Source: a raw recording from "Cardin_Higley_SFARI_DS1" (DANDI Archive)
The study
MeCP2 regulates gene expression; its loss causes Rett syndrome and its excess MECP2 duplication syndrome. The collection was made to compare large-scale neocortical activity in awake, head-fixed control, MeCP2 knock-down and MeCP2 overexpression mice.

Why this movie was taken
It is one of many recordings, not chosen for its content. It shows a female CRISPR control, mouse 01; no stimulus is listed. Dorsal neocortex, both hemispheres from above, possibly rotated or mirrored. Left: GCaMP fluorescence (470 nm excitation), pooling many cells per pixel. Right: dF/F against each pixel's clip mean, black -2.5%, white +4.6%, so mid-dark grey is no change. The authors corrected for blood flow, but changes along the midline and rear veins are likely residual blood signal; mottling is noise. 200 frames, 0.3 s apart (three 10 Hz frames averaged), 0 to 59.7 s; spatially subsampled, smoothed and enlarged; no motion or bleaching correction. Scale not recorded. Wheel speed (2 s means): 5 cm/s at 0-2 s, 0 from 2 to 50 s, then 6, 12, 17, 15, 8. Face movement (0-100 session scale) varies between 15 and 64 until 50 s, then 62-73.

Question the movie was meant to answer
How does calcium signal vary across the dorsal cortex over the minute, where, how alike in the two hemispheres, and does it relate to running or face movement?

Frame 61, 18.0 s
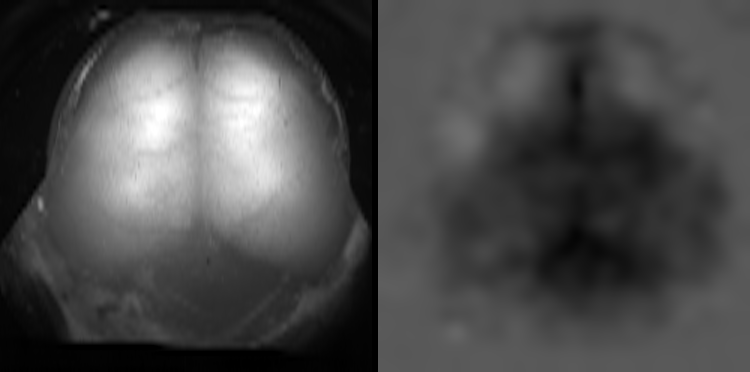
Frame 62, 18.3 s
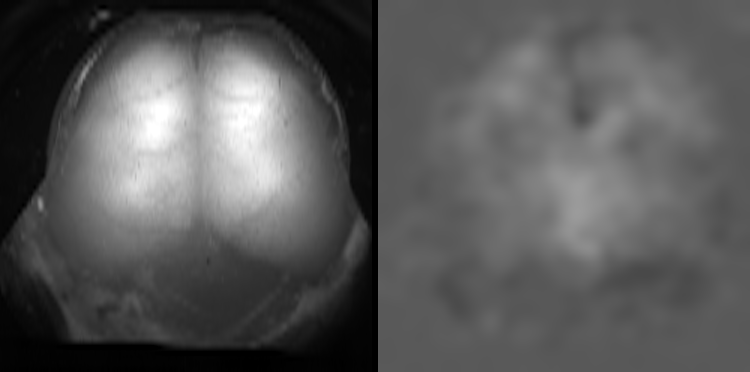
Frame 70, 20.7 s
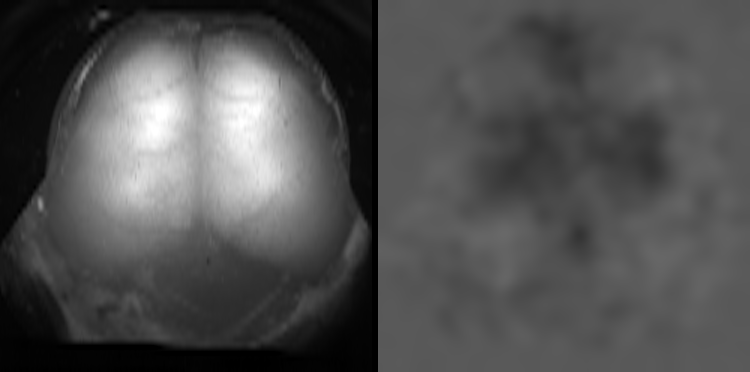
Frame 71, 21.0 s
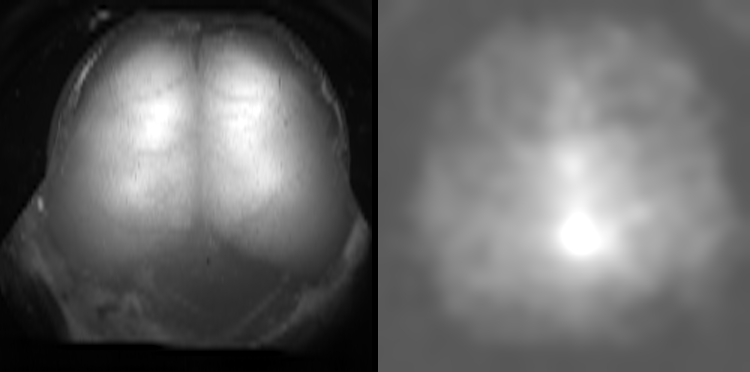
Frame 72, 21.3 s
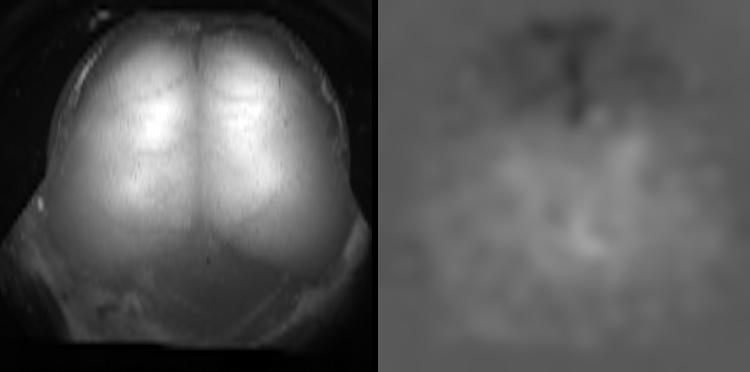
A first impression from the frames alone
Frontolateral cortex escapes the deepest lows and is left out of the rise that ends one. Seen: during two long lows with little face movement, a mirrored frontolateral pair stays near or above its mean (15.6-16.2, 31.5-33.0 s; conspicuous at 32.4 s) while the rest of cortex is far below. At 33.9 s, when central and posterior cortex jump up, the pair sits slightly below its mean. The notes record almost no correlation of this pair with face movement (0.03-0.2), against about 0.65-0.70 for the central patches. Inference: frontal premotor networks may have their own drive, perhaps an internally generated quiet-state activity that gives way when sensory cortex is engaged. Exceptions exist: the pair joins the low at 17.1-17.4 s and 42.0 s and the rise at 42.3 s. Incomplete blood correction that differs between regions could mimic this, but the sharp mirrored borders make that less likely.

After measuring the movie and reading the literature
Frontal-side cortex partly decouples when mouse rests
While the mouse sits still, a matching patch at the front-side of each half of its brain varies partly on its own, so it sometimes stays up when the rest of the visible cortex goes quiet, much as already published for this region at rest.

The reader's frames are right; the rule drawn from them is not. In the immobile stretch, when central and posterior cortex are both low, the frontolateral pair is clearly up in 6 of 40 frames; if it varied with no link at all to the rest, about 11 would be expected. It is left out of 1 of the 8 largest rises, and two long lows, at 22-24 s and 43-46 s, include it fully. Its independence from face movement holds here (0.10-0.23 against 0.63-0.68 for central cortex) but reverses in the same mouse's other recording (0.70 against 0.45).

What is seen is this. At 15.9 s and 32.4 s both frontolateral patches are 0.3-0.9% above their mean while central and posterior cortex are 1.0-1.8% below; at 33.9 s the rest jumps and the patches do not. After central and posterior signals are removed, left and right patches still vary together (0.88; 0.83 with midline signals also removed), in compact mirrored areas, decaying within about 1.5 s. Measured image motion is under 0.02 px and changes nothing; a cruder estimate that suggested otherwise was itself produced by frontal brightening. The clip-mean baseline exaggerates the contrast, because the run lifts central cortex more, but the opposite signs at 15.9 and 32.4 s survive re-baselining. The low at 33.9 s does not: the patches are simply unchanged.

In 5 of 5 other movies the bilateral module appears, though posterior and central pairs also share residuals; several escape frames recur in only 1 of 5, a knock-down mouse. Coupling to posterior cortex is looser at rest in main and 3 of 4 testable others, but only 1 of these 5 recordings passes a state-shift test; for coupling to central cortex 2 of 5 pass.

The simplest account is low gain plus an own bilateral fluctuation that coincides with lows by chance (about 70%). PMC10592480 reports, with pupil tracking in five mice, that anterior lateral frontal cortex desynchronises from posterior cortex at rest and fluctuates without obvious movement. Its prediction of greater bilateral symmetry at rest holds in 3 of 5 recordings here, not in main.

Untested: pupil-defined arousal, atlas identity, jaw movement, and a reference channel. Area name, internal drive and neural origin are therefore inference, and unequal blood correction (about 12%) stays open. I cannot verify which correction this clip carries. The dataset's own paper was not found.

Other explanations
1. Unmeasured orofacial movements (jaw, tongue) drive FL. For: in rec_16170805 immobile FL tracks face movement at 0.70. Against: r is 0.10-0.23 here. The face trace is one 2 s average and cannot separate jaw from whisker, so this cannot be tested. About 15%, and may mix with the best explanation.

2. Regionally unequal blood correction. For: strongest signals lie at midline and rear vein, and the record calls the files raw and describes dF/F computed for display, so I cannot verify which correction this clip carries. Against: compact mirrored patches, residual survives with or without midline regressors, decay within about 1.5 s. About 12%; no 405 nm or reflectance trace to settle it.

3. Brain movement at the steep brightness edge (4-5% per px at FL). Measured shift at most 0.016 px, giving below 0.1%; front and rear estimates hardly agree (r 0.22, 0.03), so it is mostly noise. The control shifts were imposed on interpolated frames, so movement hidden by line skipping is not excluded. About 3%.

4. Processing. The clip mean includes the run, lowering the rest baseline unequally (FL -0.3, central -0.7 to -0.8): it exaggerates the contrast and makes FL look slightly low at 33.9 s, but opposite signs survive re-baselining. Display clipping touches central ROIs in 2 and 5 immobile frames and FL in none. Averaging 3 frames and smoothing raise local correlation but do not by themselves make mirrored distant patches agree.

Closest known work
PMC10592480 (Cell Rep 2023), opened. Same: awake head-fixed mice on a wheel, widefield calcium with blood correction; anterior lateral frontal cortex desynchronises from posterior cortex during rest, more so at lower arousal (smaller pupil), becomes more bilaterally symmetric, shows minimal net activation in locomotion, and fluctuates without discernible sensory input or motor output. Its text on Figs 4E, 5A, 5D, 6A, 6C says these plot it; figures not viewed. It notes the region could be ALM. Different: Thy1-jRGECO1a males, five mice, pupil tracking, windowed correlations. Left as new: only the description of single lows and one missed rise in this clip, which is no more frequent than chance overlap.

PMC13345138 (preprint), passages opened: behaviour-dependent network states in voltage imaging; nothing on this pattern in the passages read.

PMC10120783, abstract only: M2 functional connectivity at spontaneous locomotion transitions; related area, different question.

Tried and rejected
- Phase correlation for motion returned exactly zero on every frame; replaced by gradient regression.
- Brightness-based motion regression seemed to explain 84-88% of FL; rejected because simulated FL brightening fakes a 0.11 px shift and a high-passed estimator does not.
- 'FL escapes deep lows' as a rule: rejected (20% of 69 frames; 6 of 40 against 11 expected if unlinked).
- 'FL is left out of rises' as a rule: rejected (1 of 8).
- 'FL is unrelated to face movement' as a trait: rejected in the same mouse (0.70).
- Mirrored residual as peculiar to FL: rejected; posterior and central pairs also have it.
- State-dependent FL-posterior coupling as shown by these movies alone: not established (1 of 5 past the state-shift null).
- Clipped midline regressors creating the residual: rejected (0.88 without them).
- One last search was refused for lack of quota.

